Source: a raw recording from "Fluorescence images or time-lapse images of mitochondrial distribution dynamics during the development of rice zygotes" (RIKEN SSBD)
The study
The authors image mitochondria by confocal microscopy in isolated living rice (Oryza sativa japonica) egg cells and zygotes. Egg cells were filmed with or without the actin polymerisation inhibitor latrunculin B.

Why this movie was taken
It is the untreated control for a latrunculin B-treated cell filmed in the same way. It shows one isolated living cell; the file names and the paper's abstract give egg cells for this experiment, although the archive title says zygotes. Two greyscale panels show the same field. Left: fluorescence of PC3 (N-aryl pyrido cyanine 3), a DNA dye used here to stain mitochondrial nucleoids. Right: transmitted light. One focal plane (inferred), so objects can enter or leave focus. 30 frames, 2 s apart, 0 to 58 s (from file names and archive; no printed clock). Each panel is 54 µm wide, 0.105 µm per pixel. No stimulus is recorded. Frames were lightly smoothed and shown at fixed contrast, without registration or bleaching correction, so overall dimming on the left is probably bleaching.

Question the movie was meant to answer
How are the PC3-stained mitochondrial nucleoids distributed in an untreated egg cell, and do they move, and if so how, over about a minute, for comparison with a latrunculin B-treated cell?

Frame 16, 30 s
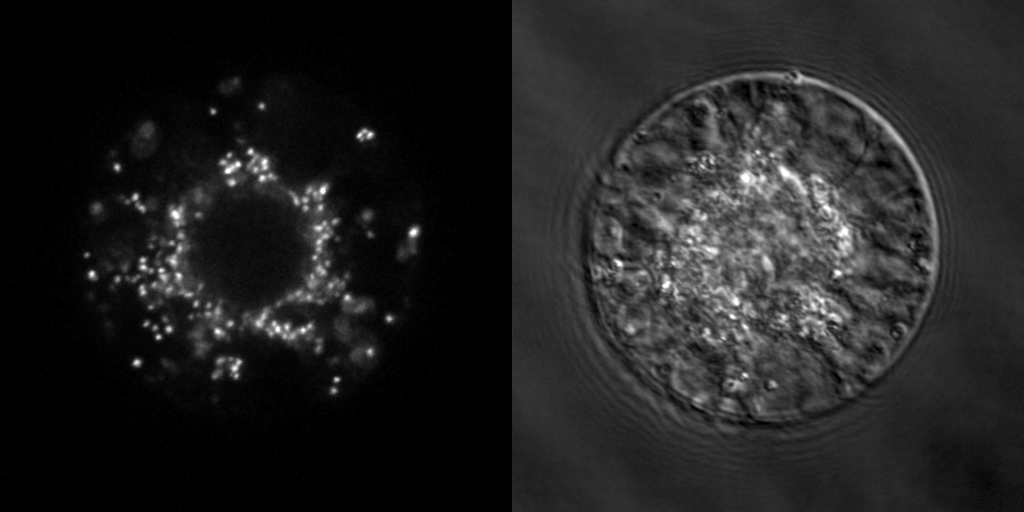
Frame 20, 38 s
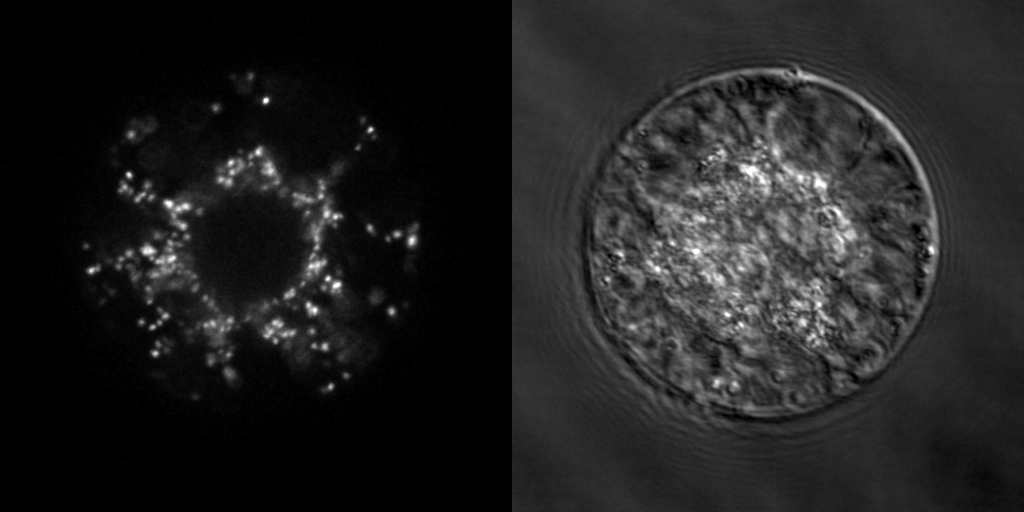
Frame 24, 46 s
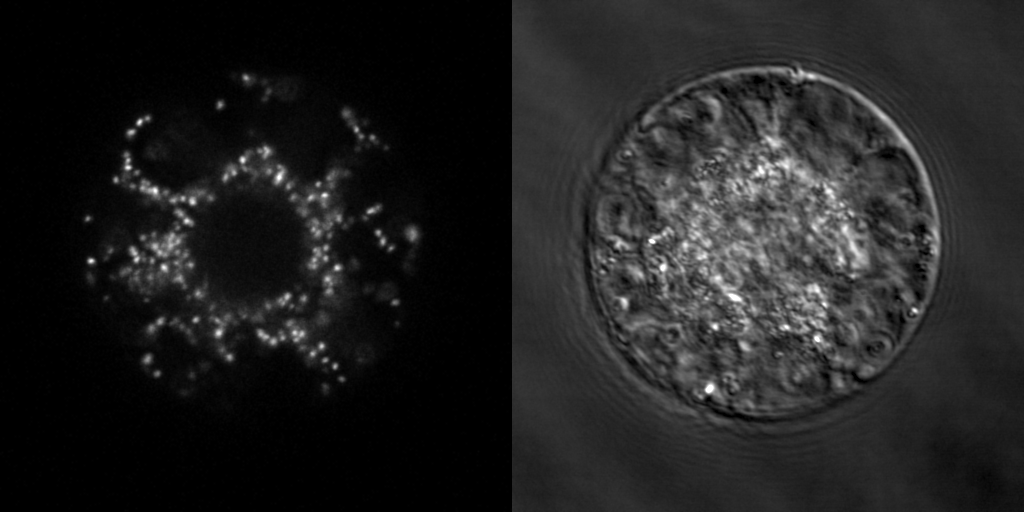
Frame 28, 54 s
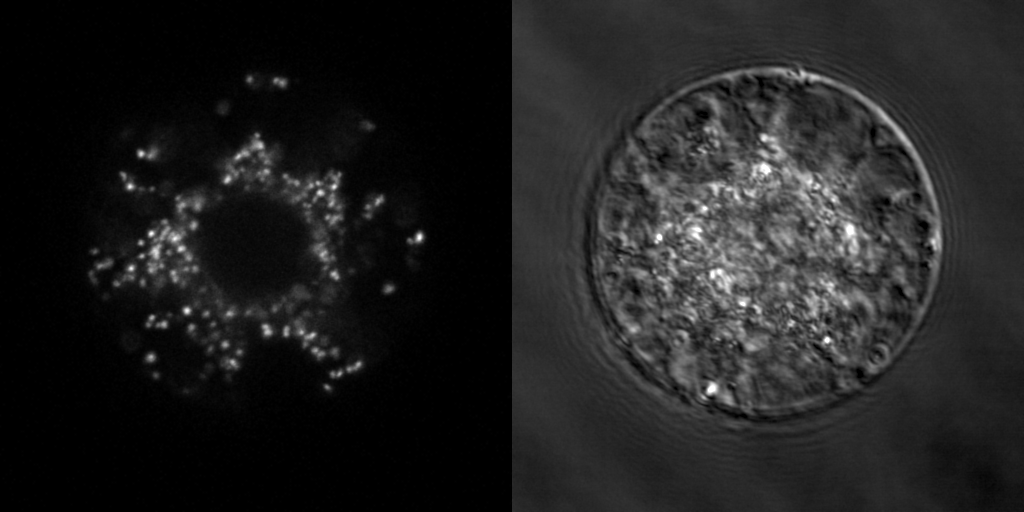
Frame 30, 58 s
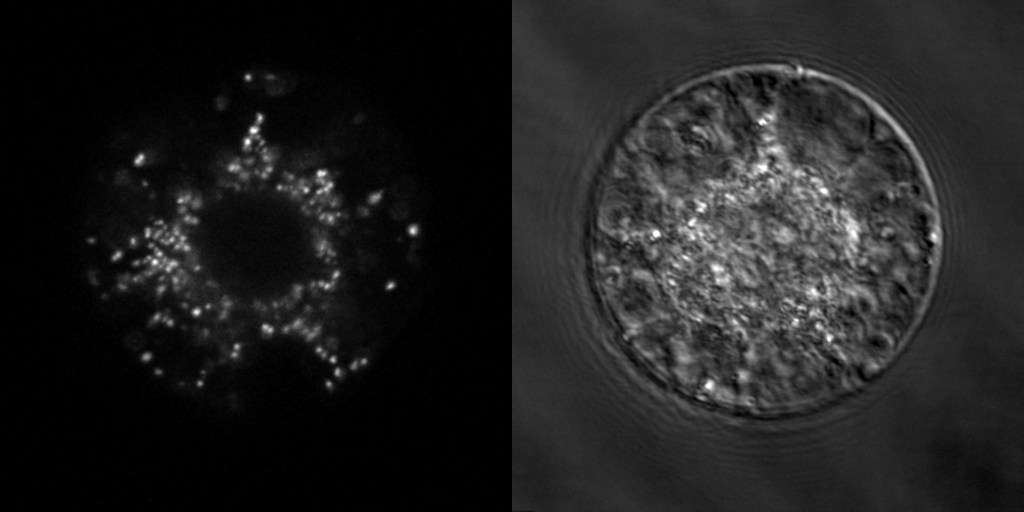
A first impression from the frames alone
A strand appears to exist well before mitochondria and granules enter it. In transmitted light a line already runs outward from the tuft in the 40s of the movie, while nucleoids remain in the arch or tuft. Granules and nucleoids occupy it only at 56-58 s. This order suggests that strand formation and cargo entry are separate steps, so something other than the presence of a strand may gate loading. A change of focal depth could mimic the delay.

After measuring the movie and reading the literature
A cytoplasmic line refills with mitochondria; no gate shown
In one rice egg cell, one faint line beside a clear area stays visible for over 20 seconds while its middle shows almost no in-focus mitochondria and then fills within about 4 seconds, but across the cell such lines do not precede filling more often than chance, so the movie does not show strands made first and loaded later.

Tests that would settle this, a z-stack with tonoplast and actin markers and a second untreated cell, cannot be run. The one general test possible here came out against the proposal. Around the cell perimeter, the middle stretch filled with nucleoids after at least five empty frames in 12 to 17 detected events, depending on threshold; a transmitted-light ridge was already present in 2 to 4 of them, against a baseline of about 25%. Lines do not herald filling more than chance.

The cell is one isolated rice egg cell, with mitochondria packed around the nucleus and small tufts. At 12 o'clock a tuft points along a bright line beside a large smooth region, presumably vacuole. The first reader proposed a strand formed well before its cargo, so that something else gates loading.

For this one event, part is real. After registration the line is measurable from 36 to 54 s while its middle, 12.6-14.2 um from the cell centre, has PC3 near background from 30 to 54 s. Then nucleoids reach it: the front goes from 11.55 to 13.44 um in 4 s, about 0.5 um/s (similar for the outermost spot), with granules in transmitted light. Bleaching would do the opposite.

The order is not as claimed. The line is continuous from 10 s by one scaling and 24 s by another, not the 40s. The sector carried nucleoids and granules at 0-14 s, one lay at the inner part at 28 s, and another rode the outer part at 26-44 s. Against my reading, the ridge was weak and 9 degrees away during the early cargo, so that may have been a neighbouring lane, and at 48-52 s the line is nearly empty.

Emptiness is also qualified. At 42 s a ringed, defocused body crosses the line and a faint diffuse PC3 glow lies at the same spot, above control. Transmitted light collects from a thicker slice than confocal fluorescence (established knowledge), so off-plane cargo can make a strand look empty; its depth is inferred.

The line's identity is open: it borders the smooth region and is curved at 38 s, and other ridges stay nucleoid-free almost throughout. The latrunculin B cell is no matched control, and the source paper was not found.

Strands carrying streaming organelles are known (PMC2504477), as is their dynamic nature. I judge this ordinary streaming along a shifting lane or vacuole edge, about 70% likely, with mechanism untested; a loading gate is about 4% likely.

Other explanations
1. The line is an edge of the smooth body (tonoplast or refraction edge), not a cytoplasmic strand until granules arrive. About 40%, overlapping the main account. For: it borders the smooth region and at 38 s is curved like an outline; ridges in two other windows are nucleoid-free in 30 of 30 and 29 of 30 frames. Against: a nucleoid sits on its outer part and granules later file along it.

2. Cargo moved in from another focal plane. About 20% as main cause of the refill, higher as a contributor. For: transmitted light integrates more depth than confocal PC3; glow and ringed body at 42 s. Against: the front is farther out in each of three frames, though spot identity is unproven and a tilted lane entering focus could look alike.

3. A separate gate on loading of a pre-formed strand. About 4%. For: this one event; nearly empty line at 48-52 s. Against: earlier cargo in the sector; ridge-before-filling is no commoner than chance; random arrival suffices; n = 1.

4. Bleaching, drift or splice. Below 2%. Overall signal fell (13.7 to 8.1) while the site brightened; frame differences are steady; frames registered.

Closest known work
Nearest opened: PMC2504477 (passages): nucleus-oriented transvacuolar strands contain F-actin cables that are tracks for the most vigorous organelle streaming. Same: radial strands with moving organelles. Differs: leaf and onion epidermis; no comparison of strand onset with cargo entry in the passages read. Left as new: only one timed refill in a rice egg cell.

PMC4411111 (opened): strands are dynamic tonoplast-bounded tubules thought to distribute cytoplasm and organelles; formation ascribed to actomyosin. Differs: Arabidopsis seedlings, no cargo timing in the passages read.

PMC1190192 (passages): tobacco vacuole in 3-D with strands radiating from the nucleus and large membrane surfaces; an optical line may be a sheet. No cargo timing in the passages read.

PMC10095797 (passages): mitochondria associate with F-actin in Arabidopsis zygotes; latrunculin B breaks up their filaments. Different species and stage.

PMC13680970 (passages): direct and indirect organelle movement. PMC8113587 (passages): PC3 dye. Ruthardt 2005 (BY-2 strand dynamics) seen only as a citation in a check, not opened.

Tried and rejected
- Line onset in the 40s: rejected; continuous from 10 s or 24 s depending on scaling.
- Line empty until 56 s: rejected for the sector and the outer end; holds in-plane for the middle only.
- Ridge as forerunner of filling: 2 of 12 to 4 of 17 events, baseline 25%; the detector does recover the target event. Limits: neighbouring windows duplicate some events, and one ridge scale was used.
- Ridge as strand marker: the nucleoid-lined file near +50 deg at 44-52 s has little bright ridge.
- Projection or averaging: single raw plane with display smoothing, no projection in the file. My PC3 values are maxima over +/-5 deg, which can only hide an empty line, not create one; ridge scores average 12.1-15.8 um, which can join separate pieces, but the line is visible in unaveraged frames. The movie is one 58 s excerpt and ends during the refill.
- Latrunculin B as control: unlike geometry.
- Drift, bleaching, splice: excluded.

